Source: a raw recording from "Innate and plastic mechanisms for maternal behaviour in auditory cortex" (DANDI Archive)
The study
The authors imaged calcium in excitatory or inhibitory neurons of the auditory cortex of female mice while playing pure tones, recorded pup distress calls and altered calls. They ask how much of the cortex's sensitivity to pup calls is innate, and how experience with pups and oxytocin shape it.

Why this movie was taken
It is one of many recordings across animals and sound sets, not chosen for what it shows. It shows the left auditory cortex in vivo of a C57BL/6 virgin female co-housed with a mother and litter, while pitch-shifted versions of one pup call were played (the session name suggests call j1a at shifts of 3, 6 and 12, probably semitones). Sound times are not stored. Two-photon imaging, one grey panel: a calcium indicator (type not recorded) in excitatory neurons; a cell brightens as calcium rises with firing. The clip lasts 58.62 s (230 frames, about 0.26 s apart), cut from raw frames 544-777 of 980. A 5-frame running mean (1.3 s) and slight smoothing blur fast events; fine flicker is photon noise. Contrast is fixed; motion and bleaching are uncorrected. Scale not recorded; the picture may be rotated or mirrored.

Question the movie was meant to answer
Do excitatory neurons in the auditory cortex of a pup-experienced female change in brightness while pitch-shifted pup calls are played, and if so which cells and when?

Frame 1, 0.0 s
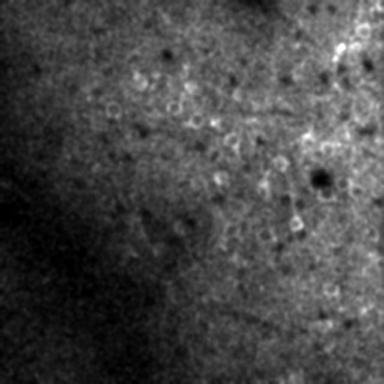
These are excitatory neurons of the left auditory cortex in a living virgin female that has lived with a mother and pups. In such cells, sound-driven input arrives from the thalamus and from neighbouring cortical neurons. When a cell fires, voltage-gated channels admit calcium, which binds the indicator and brightens the soma for longer than the spikes themselves last, while local inhibition normally keeps firing sparse and selective. The experiment asks whether shifting a pup call's pitch changes which neurons respond, a test of how broadly an experienced cortex accepts the call.

Many somata appear as rings because the indicator fills the cytoplasm but stays out of the nucleus. One bright cell below the field's centre sends out a thin, straight process, probably its apical dendrite. The haze between somata is neuropil, the pooled dendrites and axons of labelled cells. Small dark gaps are probably unlabelled interneurons, glia or capillaries, and the large dark disc is probably a vessel in cross-section. The dim flank may reflect weak expression or a shadowing surface vessel, so silence there cannot be inferred.

A few somata are already brighter than their neighbours, but one frame cannot separate recent firing from high resting calcium or strong expression, so this is the baseline for later changes.

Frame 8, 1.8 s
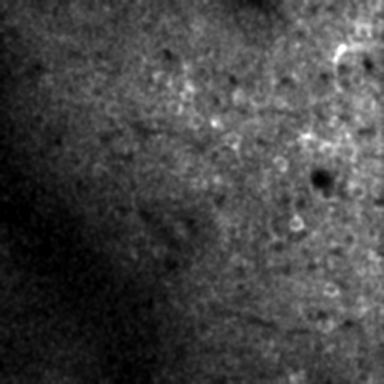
A scattered group of excitatory neurons loses its extra brightness together, probably as calcium clears after a shared burst that began before the clip. A cell just below the soma left of the vessel, another nearer the dim flank and a tapered cell beside the upper cluster all start well above their surroundings and fade mainly between about 0.8 and 2.0 s. The neuropil falls by about 5% over the same time, as expected if many labelled dendrites and axons had been active too (PMC5519560). The dim flank falls as well, so part of this could be scattered light or a change in illumination.

The vessel, the process-bearing neuron and most ringed somata hold their form, so a large change of depth is unlikely; the small changes in thin processes and dark gaps are no bigger than photon noise. A brief movement could still have helped to dim some cells. Sound may have driven the burst, but its onset lies before the clip and no sound times are stored. The opening frame shows active cells, so it is an unsafe resting baseline.

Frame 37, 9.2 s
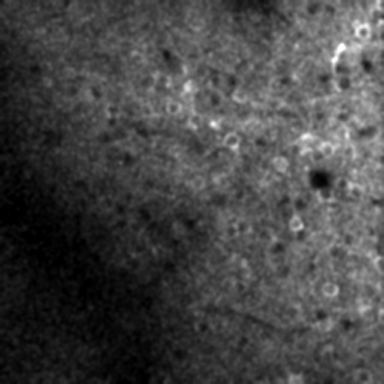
The excitatory neurons are mostly quiet in this stretch, and the tissue holds nearly still. The neuron below the vessel keeps its thin process, which flickers with photon noise and weakens clearly only for about a second near 8.5 s, while its soma stays similarly bright. A dendrite cannot vanish and regrow so fast, so a momentary displacement or noise is the likely cause. Because the process runs almost within the plane, it could equally be a basal dendrite, so "probably apical" was too firm.

One small soma near the upper edge of the labelled region brightens weakly around 7.2 s and is gone within about a second, as a few spikes would produce, but it is too faint to count with confidence. The curved process and the ring above it do not change beyond noise.

The neuropil stays within about 2% of its usual level until 8 s, then begins a small rise, perhaps the start of wider activity among the labelled dendrites and axons. Brief or weak spiking in single cells could still be hidden by the averaging.

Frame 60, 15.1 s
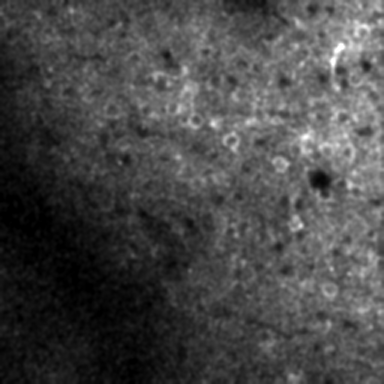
Several excitatory neurons now brighten briefly, probably because they fire. Around 10 s three scattered cells rise together: the cell below the soma left of the vessel, which was also bright in the opening second, one near the upper-left edge of the labelled region and one in the lower field. All three fade by about 11.5 to 12 s, and the neuropil peaks with them by 2 to 3%, so a shared input, perhaps sound, is possible.

A fourth neuron, near the dim flank, gives a cleaner signal. Its soma appears at about 11.5 s, stands out at 12.0 s and has faded by 13 s. With the averaging removed, it rises within about one frame and then loses roughly a third to a half of its signal per frame, the shape expected when spikes load a soma with calcium that is then cleared. The surrounding structures stay in focus, so refocusing is unlikely.

From about 14 s the neuropil in the upper-left part of the labelled region brightens by more than a tenth, while the lower right barely changes, which suggests local activity rather than a change in illumination. A small tissue shift accompanies it, so the faint rings seen there by 15.1 s may partly be refocused cells.

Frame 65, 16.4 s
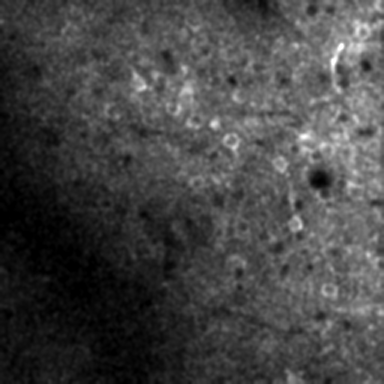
A tapered, probably pyramidal neuron beside the upper cluster now probably fires. Its soma, with a pointed upper end, emerges from the neuropil between about 15.9 and 16.4 s in the same place as the tapered cell that was bright in the opening second, so one neuron appears to be active twice. Voltage-gated calcium entry during a short burst could load a soma this fast.

The neuropil around it peaks first, near 15.4 s, at about 13% above its usual level, and is already falling by 16.4 s. The lower right of the field barely changes, so this is not a general change in illumination. In other cortex, neuropil signals reflect the pooled dendrites and axons of many cells (PMC5519560), so a local wave of input or activity may have preceded the tapered cell's burst.

A small tissue shift occurs near 15.4 s, but the rest of the field is back to its usual form by 16.4 s, when the cell is brightest. Refocusing therefore explains the tapered cell less well than firing does. The central ring and the soma left of the vessel change little, so the somatic response is sparse.

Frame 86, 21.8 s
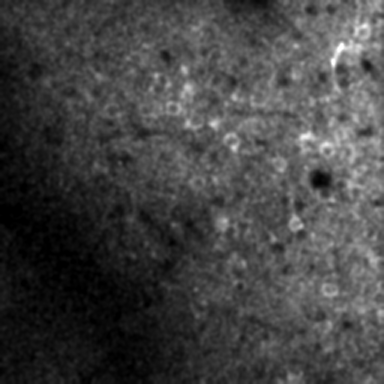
The tapered neuron fades by about 17.9 s, a course that fits a short burst followed by calcium clearance. With the averaging removed, its signal rises within a frame or two and falls over roughly three-quarters of a second. The field around it keeps its form, so firing is now the better reading. A ring-shaped soma near the upper-left edge of the labelled region also brightens weakly, peaks near 16.6 s and fades by about 18 s, so at least two neurons in that area may have been active while the neuropil there was settling.

The neurons are then quiet for about three seconds. The neuron above the vessel, the curved process and the unlabelled capillary-like line show no change that exceeds photon noise.

From about 21 s a soma-sized patch brightens left of the process-bearing neuron, reaching about two and a half times its usual contrast by 21.8 s. Its neighbours and the vessel hold steady, so modest firing is a better explanation than refocusing, although its blurred outline suggests that the soma lies partly out of the plane. No shared response across the somata appears.

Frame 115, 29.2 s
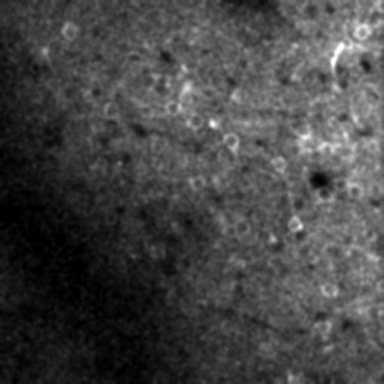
An excitatory neuron near the upper-left edge of the labelled region probably fires again. Its cytoplasmic ring emerges between 28.2 and 29.2 s, in the same place as the ring that brightened weakly near 16.6 s. A smaller patch below and to its left follows about half a second later, so the two probably belong to different cells or to a soma and a separate process. The rest of the field holds its form, and a burst of spikes loading the cytoplasm with calcium is a better explanation than refocusing.

The patch left of the process-bearing neuron stays bright until about 22.8 s and returns to rest by about 24 s, a slow fall that fits repeated spiking and calcium clearance. The neuropil in the lower right then rises by about 5% near 24 s, while the upper left does not.

Around 25.6 to 26.1 s a brief tissue movement alters many structures together: the curved process's sideways limb brightens, the ring above it and the compact soma dim, and several somata blur. They recover by 26.6 s. No population-wide response of somata appears.

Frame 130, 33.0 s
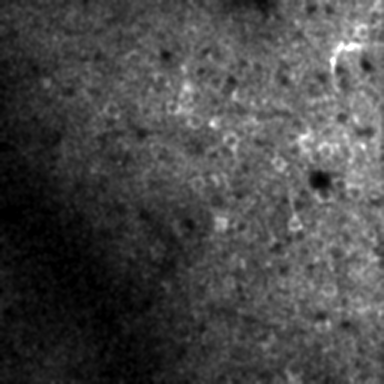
The excitatory neuron near the upper-left edge of the labelled region returns to rest: its ring is faint by 29.9 s and gone by 30.5 s, and the smaller patch beside it follows. Calcium clearance after a short burst can be this quick. In mouse visual cortex, single-spike signals decay in about 0.14 s with GCaMP6f and 0.55 s with GCaMP6s (PMC6664352). The indicator here is not recorded, but the fall does not argue against firing, and the surrounding field stays in focus.

Near 30.5 s a small bright spot to the lower left of the process-bearing neuron brightens for about a second, and that neuron's thin process weakens briefly near 31 s before recovering by 32.3 s. Both are short and weak, so a slight displacement could explain them.

By 33.0 s a filled, soma-sized patch has appeared left of the process-bearing neuron, in the same place as the 21.8 s candidate, as a repeated burst in one cell would produce. The curved process regains its sideways limb in the same step, so a small movement may accompany it. No shared somatic response appears.

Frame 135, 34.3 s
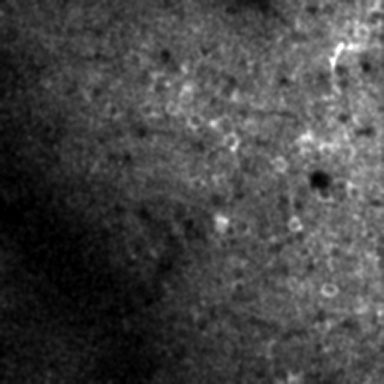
The filled cell left of the process-bearing neuron is a strong candidate for a firing excitatory neuron. It brightens from 33.0 s, peaks around 33.8 to 34.0 s at about twice its resting brightness and partly dims by 34.3 s. With the averaging removed, it jumps within about one frame near 33.5 s and then falls away over the next second. A fast rise with a slower decay is what spike-driven calcium entry and clearance produce; the averaging explains why the displayed rise looks gradual. Its modest brightening in the same place near 22 s was probably an earlier burst, but without sound times neither can be tied to a call.

The curved process's sideways limb also brightens, but for only about two frames near 33.4 s, so a brief displacement or a signal in that process accompanies the onset. The filled cell outlasts it, while the process-bearing neuron keeps its thin process and the vessel holds still, so movement alone does not explain the soma. The neuropil rises by about 4% near 33.3 s and is falling by 34.3 s, a small field-wide increase; the other somata show no matching response.

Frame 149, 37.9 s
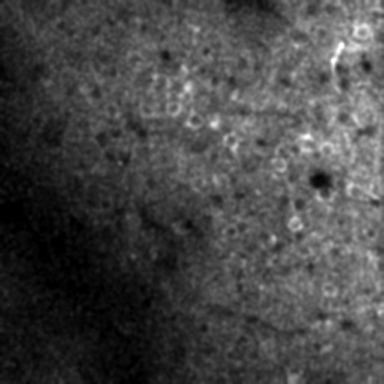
The filled cell left of the process-bearing neuron returns toward rest, losing most of its brightness between 34.3 and 34.8 s and nearly all of it by about 35.6 s. Because each frame pools 1.3 s, the abrupt step is expected when the brightest moment leaves the average; the underlying fall fits calcium clearance over about a second. Most neighbours hold their form throughout, so this decay supports firing.

The other somata stay near rest. The rings above the vessel and the unlabelled capillary-like lines vary no more than photon noise, and the lower-field oval ring dims only slightly and briefly near 36 s. The neuropil rises by a few percent near 36 s, falls back by 37.4 s and is rising again at 37.9 s.

At 37.9 s an angular soma or process appears on the far side of the vessel, and a bright strand appears beside the soma left of it. They arrive together with the neuropil rise, so they could be dendrites gaining calcium or structures brought in by a small shift. No shared somatic response appears.

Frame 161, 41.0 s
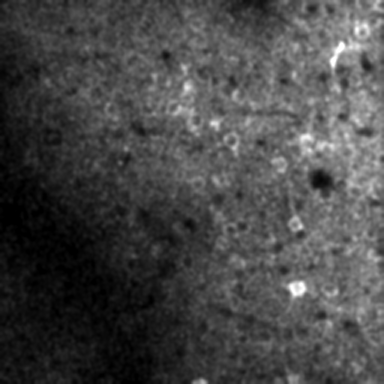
Activity builds across the field, and a neuron in the lower field, below the process-bearing cell, probably fires a burst at its end. Its soma is barely above the neuropil at 40.4 s and outshines nearly every other soma by 41.0 s, with a faint thin process, probably a dendrite, below it. Spikes opening voltage-gated calcium channels could load a soma this fast. The process-bearing neuron keeps its process and the vessel holds still, so refocusing is a weak explanation; the averaging makes the onset appear up to half a second early.

The neuropil rises by about 6 to 8% in most of the field near 38.7 s, dips near 39.2 s and rises again by 40.4 s. It probably reflects many dendrites and axons, although the dim flank rises too and scattered light or illumination could contribute.

Around 38.4 to 38.9 s the angular structure beside the vessel and bright spots above and below the soma left of it light up, then fade by about 39.7 s. A small shift or dendritic calcium could explain them. A soma at the lower edge, cut off by the field, brightens from about 39.9 s and stays bright, as repeated spiking would produce.

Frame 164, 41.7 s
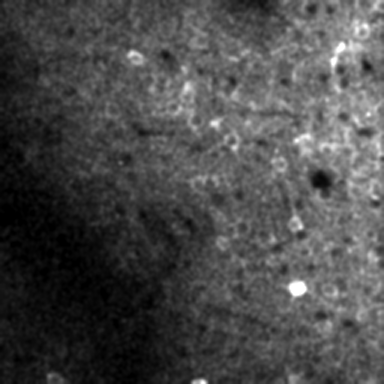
The lower-field excitatory neuron is at the height of its calcium rise, and other neurons join it one after another. Its soma saturates the display from about 41.2 s and stays there to 41.7 s, so its true peak is cut off and the plateau cannot time the spikes.

A second neuron, left of the upper cluster, probably fires about half a second later: its cytoplasmic ring is absent at 41.0 s, faint at 41.2 s and bright by 41.7 s. It lies well away from both the upper-left ring seen at 29.2 s and the tapered cell, so it is a new cell. A soma also begins to emerge at the lower edge of the dim flank, showing that this flank contains labelled cells, while the soma at the lower edge brightens further.

These staggered onsets fit scattered neurons recruited in turn better than one movement that reveals them all at once. The neuropil reaches its highest level of the clip, about 8 to 10% above usual over most of the labelled region, so activity may be widespread although few somata show it. Sound, spontaneous activity or arousal could drive this. Small changes in rings above the vessel leave a slight shift possible.

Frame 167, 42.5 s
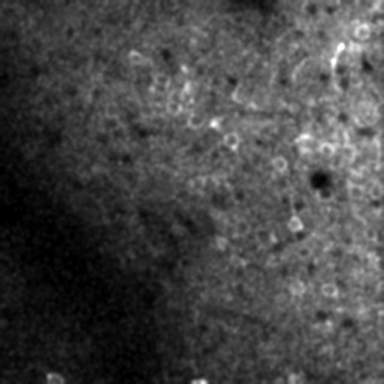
The lower-field neuron loses its extra brightness as calcium clears. It stays near saturation until 42.0 s, drops sharply by 42.2 s and is a faint ring at 42.5 s. The sharp step is expected from the averaging, because the brightest moment leaves the 1.3 s average all at once. With the averaging removed, the cell rises over about two frames from 41.2 s and decays within roughly another second, although saturation makes its peak and early decay uncertain. The faint ring probably holds residual calcium.

The ring left of the upper cluster, which never saturates, shows the course more clearly: a jump at about 41.7 s, then a fall of roughly half per frame. A decay of a few tenths of a second lies within the range measured for common indicators (PMC6664352), so the fast fall does not argue against firing. Its later onset also makes one shared movement less likely.

The soma in the dim flank, later still, remains bright, as does the soma at the lower edge. The neuropil falls steeply from its peak, so a broad episode of activity appears to be ending. A small shift may contribute, but the process-bearing neuron stays steady.

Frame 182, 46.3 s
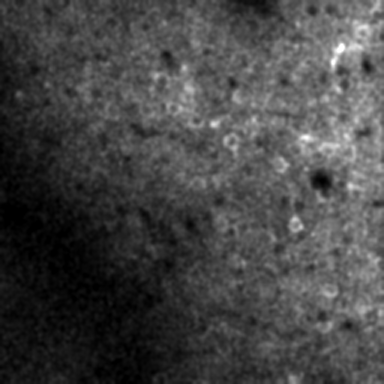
The active neurons return to rest. The lower-field neuron's faint ring merges with the neuropil by about 43.5 s, the ring left of the upper cluster is gone by about 43.0 s, and the soma in the dim flank fades over the same second. The soma at the lower edge decays more slowly, still slightly bright near 44 s, as calcium would after longer or repeated firing. These separate time courses fit clearance in individual cells better than a movement that would remove all of them together.

The neuropil drops to a little below its usual level by about 43 s, which marks the end of the broad episode. Only the upper left rises again, by about 5% near 46 s.

The faint ring farther left of the upper cluster remains in view, but its brightness does not change beyond photon noise, so it gives no sign of firing. Between 45.6 and 46.3 s the tissue shifts slightly sideways, by much less than a soma's width, and a few structures near the vessel blur. The process-bearing soma stays similarly bright. No new somatic response stands out.

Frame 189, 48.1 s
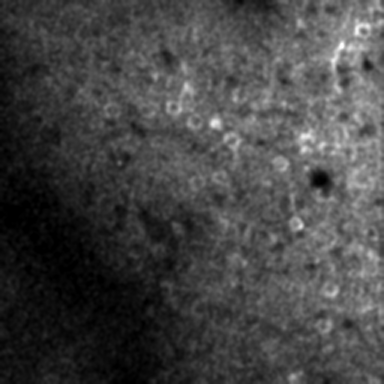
The excitatory neurons are quiet, and near the end of this stretch the tissue begins to leave the plane it has held for most of the clip. Until about 47.5 s the field keeps its usual form. Between 47.6 and 48.1 s several structures then change together: the soma left of the vessel turns from a ring into a disc without brightening, the bright tissue just above the vessel breaks into a clump, and the cell to its right dims. A change of depth explains this joint rearrangement better than firing would.

The compact soma just up and left of the central ring brightens over the same step and fills out by 48.1 s. Calcium could have risen in it, but the timing suggests that more of the cell has entered the plane.

The faint ring left of the upper cluster is visible again by 48.1 s, with too small a change to separate from noise. The process-bearing neuron stays bright, the neuropil shows no clear field-wide rise, and no population-wide response appears.

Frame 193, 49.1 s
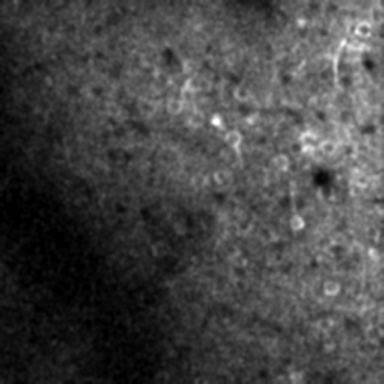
The tissue moves steadily away from its usual plane, while one compact soma remains a candidate for raised calcium. The central ring's faint process lengthens below it by 48.9 to 49.1 s, the curved process thins to a straighter strand, and the bright clump above the vessel opens toward a ring. The whole field also slides slightly, about a tenth of a soma's width or more, so depth and sideways movement come together. The soma left of the vessel opens from a disc into a dimmer ring from about 48.6 s, so its disc was probably a different slice through the cell. Rings in the upper cluster weaken.

The compact soma stays bright throughout and becomes tighter, even as the rings on either side change. Sustained calcium after a burst would fit, because its brightness now slightly outlasts the averaging window. However, its rise began with the tissue movement, so a more complete cut through the cell fits at least as well, and it may simply be strongly labelled. No shared response appears.

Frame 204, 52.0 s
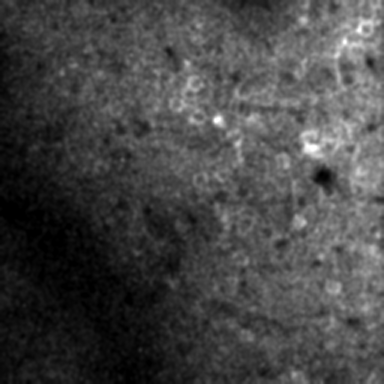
The tissue moves to a different depth again, and most apparent changes among the excitatory neurons follow that shift. The central ring breaks up by 50.2 to 50.7 s, leaving a clump and part of its process. Several somata in the upper cluster then sharpen into separate rings from 50.9 to 52.0 s, while the lower-field oval ring becomes a filled disc and the curved process dims. The unlabelled capillary-like line also changes course, which firing could not readily cause.

The compact soma up and left of the central ring stays bright throughout. Because it persists while its neighbours change slice, I now give less weight to a brief entry of its cap. Over four seconds without clear decay could mean sustained firing, but also high resting calcium or strong expression.

A neuron just above the vessel first forms a C-shaped ring, then its lower side brightens by 52.0 s as the adjacent ring is lost. Calcium could have risen there, but refocusing is at least as likely. The process-bearing soma dims modestly, and no shared response appears.

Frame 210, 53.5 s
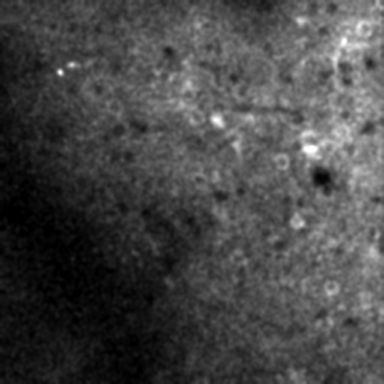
The cortex drifts through the focal plane again, and one small neurite may gain calcium as it does. Near the upper-left edge of the labelled region, two puncta, each much smaller than a soma, emerge by 53.0 s from faint spots and brighten through 53.5 s, with a faint strand trailing from one. They are probably parts of one dendrite or axon. Local calcium entry could light it, but so could a thin process coming into plane.

Depth clearly changes at the same time, so I favour the second reading. From about 52.7 s, the soma left of the vessel opens from a patch into a ring and the unlabelled capillary-like line lengthens toward the vessel; by 53.5 s the lower-field disc is a ring, the upper cluster has blurred and the process-bearing neuron has lost its process.

The compact soma and the lower side of the cell above the vessel stay bright without clear decay, fitting sustained calcium or strong expression. No population-wide response appears.

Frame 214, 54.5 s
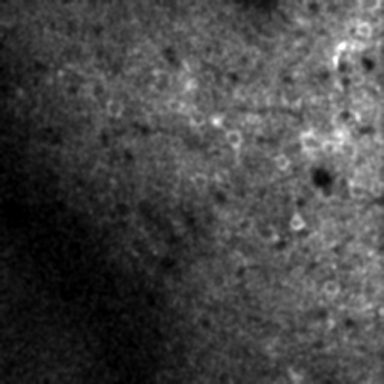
The tissue returns toward a depth seen before about 50 s, and the excitatory neurons' changes again mostly follow it. The central neuron, reduced to a clump and part of its process, regains a closed cytoplasmic ring above that process between 54.0 and 54.3 s. Meanwhile, the process-bearing neuron sharpens into a pointed, probably pyramidal, soma with a dark nucleus, and an unlabelled line, probably a capillary, emerges beside the vessel.

The bright lower side of the cell above the vessel persists until 54.0 s, then drops within about half a second, leaving a more even ring. This corrects my reading of sustained calcium or strong expression there: a brief calcium rise or a bright structure leaving the plane now fits better, and the shared timing favours the latter. The two puncta also fade from 54.0 s and are nearly gone by 54.5 s, again probably by defocus, although local calcium clearance is possible.

The compact soma falls back almost to its ordinary brightness by 54.5 s. Its extra brightness came and went with the tissue movement, which now favours a change of slice over sustained firing. No population-wide response appears.

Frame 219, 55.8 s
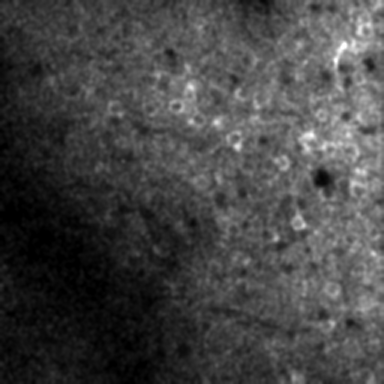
The tissue continues to settle back toward its usual plane, and refocusing explains most changes among the excitatory neurons. The unlabelled line beside the vessel, probably a capillary, is lost by 55.0 s as another emerges in the lower field and lengthens to 55.8 s. Over the same interval a sharp cytoplasmic ring forms in the upper cluster, and the left-hand ring above the vessel becomes a filled clump while the bright tissue to its right fades.

The central neuron's process shortens, and the lower side of its ring looks brighter from about 55.3 s. Local calcium could brighten it, but the increase is weak and lies where the process leaves the soma, so a thicker slice through the dendrite's base is more likely.

The compact soma stays near its ordinary brightness, with no renewed rise. The faint ring left of the upper cluster grows slightly clearer by 55.8 s, too little to call firing while the plane is still moving. No population-wide response appears.

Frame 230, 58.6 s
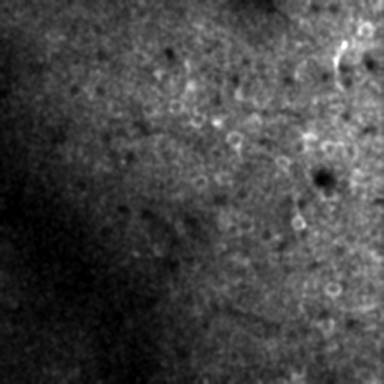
The tissue settles near its usual plane, shifted sideways by about a fifth of a soma's width, and the excitatory neurons end the clip quietly. The process-bearing neuron shows its thin process clearly by 56.8 s, as the central neuron loses the bright lower side of its ring, which supports reading that bulge as a slice through the dendrite's base. The faint ring left of the upper cluster peaks weakly near 56.3 s and has faded by 57.3 s. A few spikes could do this, but refocusing is as likely. The ring above the curved process and the lower-field oval ring are sharp at 58.6 s, and the compact soma stays at its ordinary brightness, so its earlier gain probably came from the changed plane.

Over the whole clip, several neurons probably fired brief bursts: scattered cells near 10 and 12 s, the tapered cell near 16.4 s, cells near 29 s, the filled cell at 33.5 s and the lower-field and neighbouring cells at 41 to 42 s. Each rose quickly and faded within a few seconds while most of the field held still. None can be tied to a call, and weak responses could be missed, so this does not show that these neurons ignore shifted calls.

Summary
Excitatory neurons of the auditory cortex receive sound-driven input from the thalamus and other cortical cells. Spikes open voltage-gated calcium channels, and calcium brightens the indicator in the soma, while inhibition normally keeps firing sparse. Here, most cells showed cytoplasmic rings around dark nuclei and changed little. A few rose quickly and faded within one to three seconds: three bright at the start that dimmed by 2 s, three near 10 s, one at 12.0 s, a tapered cell at 16.4 s, an upper-left ring and a nearby patch at about 29 s, a filled cell weakly near 22 s and strongly at 33.5 s, and a lower-field neuron followed by other scattered cells at 41-42 s. These courses fit brief bursts of spikes followed by calcium clearance.

The tissue held nearly the same plane until about 47.6 s, apart from small brief shifts, the clearest at 25.6-26.1 s. It then moved clearly in depth and sideways until about 55 s. Changes in thin processes and capillary-like lines before that mostly do not exceed photon noise. The neuropil brightened repeatedly, by 13% in one region near 15.4 s and by up to 10% across most of the labelled field at 38-42 s.

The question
The movie answers this in part. Yes, some excitatory neurons change in brightness during the recording, and the cells and times above are probably real firing. With the averaging removed, the best examples jump within a frame or two and decay within about a second, while most neighbours stay in focus; another recording from the same animal shows similar brief rises. The tapered cell, the upper-left ring and the filled cell each appear active twice. Whether any responds to a pitch-shifted call cannot be judged, because sound times are missing: no latency, pitch preference or repeated response can be measured. Weak or sparse responses may be hidden by noise and averaging, so this is not evidence of unresponsiveness or of an effect of pup experience.

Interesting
1. At 41.2-42.0 s the lower-field neuron, a ring left of the upper cluster and a soma in the dim flank light up in turn, with the neuropil at its highest. A broad episode of activity may have recruited scattered cells. Firing is likely; a shared cause is a guess. Unaveraged frames and sound times would test it.

2. Neuropil rises accompany several groups of active cells, near 0, 10, 15-16, 33 and 41 s. Neuropil signals reflect the dendrites and axons of many neurons (PMC5519560), so somata may fire within wider waves of input. At 15.4 s the rise is confined to one region, which argues against illumination; field-wide rises are less certain because the dim flank rises too.

3. The compact soma brightens from 47.6 to 54.5 s, just while the tissue is displaced, and returns to its ordinary level afterwards. A different slice through a strongly labelled cell is the likely cause, though sustained firing is not excluded. If the female was awake, the displacement might reflect movement or arousal. A depth stack, a calcium-independent marker and video of the animal would separate these.

